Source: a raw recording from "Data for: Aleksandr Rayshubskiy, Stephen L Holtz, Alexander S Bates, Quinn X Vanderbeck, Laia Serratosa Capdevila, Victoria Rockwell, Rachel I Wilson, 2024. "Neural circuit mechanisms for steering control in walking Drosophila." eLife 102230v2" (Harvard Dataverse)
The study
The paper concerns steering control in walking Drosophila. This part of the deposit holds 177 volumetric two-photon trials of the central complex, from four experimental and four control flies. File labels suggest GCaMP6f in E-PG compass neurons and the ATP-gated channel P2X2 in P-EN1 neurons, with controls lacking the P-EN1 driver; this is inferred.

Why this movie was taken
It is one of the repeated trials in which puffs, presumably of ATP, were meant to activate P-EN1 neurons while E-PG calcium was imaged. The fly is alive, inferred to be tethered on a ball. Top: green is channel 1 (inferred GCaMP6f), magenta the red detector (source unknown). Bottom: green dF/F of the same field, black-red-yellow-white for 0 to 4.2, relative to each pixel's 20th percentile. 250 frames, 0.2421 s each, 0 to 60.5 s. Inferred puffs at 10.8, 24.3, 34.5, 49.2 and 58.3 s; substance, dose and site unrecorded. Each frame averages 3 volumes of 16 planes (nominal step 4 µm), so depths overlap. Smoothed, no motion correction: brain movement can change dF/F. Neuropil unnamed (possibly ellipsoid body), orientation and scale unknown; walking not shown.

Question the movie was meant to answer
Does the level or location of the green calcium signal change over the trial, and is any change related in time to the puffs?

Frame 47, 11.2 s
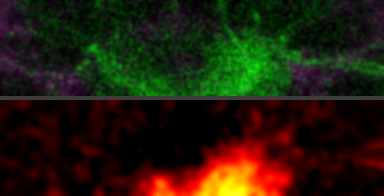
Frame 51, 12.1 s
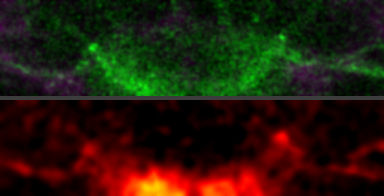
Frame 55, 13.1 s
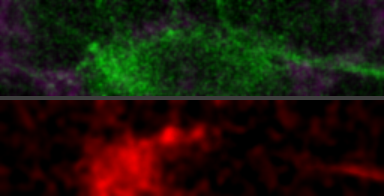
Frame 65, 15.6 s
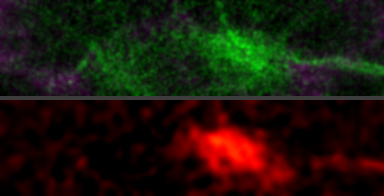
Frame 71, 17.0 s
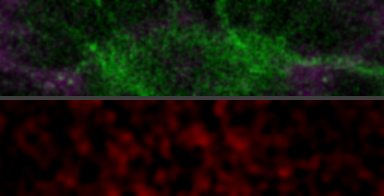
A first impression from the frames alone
The way back to the upper arch may depend on whether the displaced E-PG bump crossed the lower midline. Seen: after the first puff, activity went from the recruited flank along the lower neuropil, became stronger past the midline (12.1 s), and continued through the opposite flank (13.1 s) to the upper arch (13.6 s). After the second to fourth puffs the far-side signal stayed a weak tail, and activity climbed back up the recruited flank and onto the arch from that side (26.7-27.7, 36.9-37.4, 51.8-53.7 s). The fifth response had not crossed when recording ended, and its upper flank was brightening slightly. Inference: the compass, or a goal-directed turn, takes the shorter way back to a preferred position near the top of the arch, and the point opposite that position decides the direction. This would explain the differing routes, which bump position before the puff does not. Only one crossing was seen.

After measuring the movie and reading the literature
Pushed fly compass signal returns by either side
After puffs pushed a fly's compass signal to nearly the same place on its ring, the signal came back one way round once and the other way three times, and these few events cannot show what decided the direction.

The main tests for a cause came out negative or cannot be run. Ball rotation and the whole ring are absent, and neither the reader's rule nor the published shortest-way rule predicted return direction above baseline in 3 flies.

The observation itself is sound. E-PG compass neurons carry a bump of activity on a ring. Puffs recruited the lower right of the visible ring, at 147, 133, 129 and 128 degrees. In 1 of 4 completed responses the bump then passed the lower midline, the left flank and reached the arch; in 3 of 4 it climbed back up the right flank. The fifth is truncated. Recentring the ring, using raw green and checking the red channel did not change the routes.

Averaging matters. Each frame pools 3 volumes and 16 planes, dF/F is smoothed, and the lowest arc is cropped. This can blur a fast jump into travel, merge depths, and shift angles by several degrees. It is unlikely to create an ordered signal on the left flank over about 2 s, but z-movement is not excluded. Puffs 1 and 2 differed by only about 5 degrees before they diverged.

Why did the routes differ? In this movie, the position in the second before the puff fits 3 of 4 routes by the shorter arc, with puff 2 undecidable, contrary to the reader's statement that it explains nothing. But pre-puff signals were faint, puff 1 overran its earlier position, and puff 5 was last moving the wrong way. Scored objectively over 16 returns in 3 flies, the pre-puff rule matched 12, against 11.8 by shuffling (p = 0.63).

The reader's antipode rule matched 14 of 16 in its best window, against a majority-direction baseline of 13 and a shuffle mean of 12.5 (p = 0.26). With earlier windows it matched 11 of 15 or 12 of 16, equal to baseline, and missed puff 1 itself. "Crossed the midline" is therefore largely the first leg of the outcome and not an independent predictor. Only one crossing exists here.

The nearest opened paper is the source, PMC12279373. It reports a jump to a repeated location, returns in both directions and a compensatory turn by the shortest path, with 40% of trials returning. PMC10881397 describes the anti-goal as an unstable fixed point. What is left as new is only the untested idea that maximum displacement past the antipode chooses the route.

Seen: two routes from a similar recruited site in one trial of one fly, and also in fly 19 trial 7. Untested: the cause, any turn and any goal.

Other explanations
(a) Reader's rule, crossing the antipode of a preferred position decides (about 15%).
For: mean non-response position -25 deg, antipode about 155, and only puff 1 passed it; averaging position over about 0.7-1.2 s after the puff gives 14 of 16 matches in 3 flies.
Against: that is only 1-1.5 more than the majority-direction baseline (13 of 16) and shuffled displacements (12.5, p = 0.26). With earlier windows, before puff 1 had moved far, it fell to 11 of 15 or 12 of 16, exactly the baseline, and it got puff 1 itself wrong (arc to home -168 to -176, route +). So the crossing appears only once the far-side movement is under way. fly19_trial07 puff 1 and fly22_trial07 puff 4 fail in the best-scoring window. The preferred position was fitted on the same movies, and n = 1 crossing here. In its favour, fly19_trial07 puff 1 did later pass about +80 and continue over the top.

(b) Turning or drift unrelated to a goal (about 30%). For: neither rule beats baseline, bumps cross the bottom spontaneously, and 60% of the source's trials do not return. Against: four ends at the arch in this movie.

(c) Weaker puff 1 drive (peak 3.05 against 4.0-4.1) with a lower-lying bump that kept drifting (about 10%). For: amplitude and position differ. Against: travel continues after decay.

(d) Image artefact, including depth averaging (about 5%).

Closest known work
Nearest opened: PMC12279373 (source). Same: P-EN1 puffs, fixed jump site, both return directions, shortest-path return to the pre-puff position. Left over: whether the maximum displacement relative to the antipode decides the route, which these movies do not establish. PMC10881397 (opened): goal a stable and anti-goal an unstable fixed point of steering, PFL2 raising turning speed there; tested with 90 and 180 deg visual jumps, not P-EN1 puffs. PMC10881393 (opened): heading-goal comparison circuit; keyword search found no P2X2 or bump-jump passage. Green et al. 2019: not opened (an id tried from memory was not in the collection), known only through the source's citation. PMC5440168: abstract only, angular-velocity cells that update the bump.

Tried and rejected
My own first draft's unblinded count (8 matches, 2 mismatches for the pre-puff rule) is withdrawn; the objective score replaces it. Both rules failed to beat within-fly or within-movie shuffles and the majority baseline. In-plane motion and clipping: rejected as the cause of the routes; z-movement not excluded. Ring-centre error: routes unchanged. Two-site exchange instead of travel in puff 1: sequential lower-left, left flank, arch signal favours travel, but both lower lobes coexist for about 1 s. Several fly 19 returns contain frame-to-frame jumps above 90 deg, so their direction is itself uncertain. Ball rotation and the uncropped volume: not available.

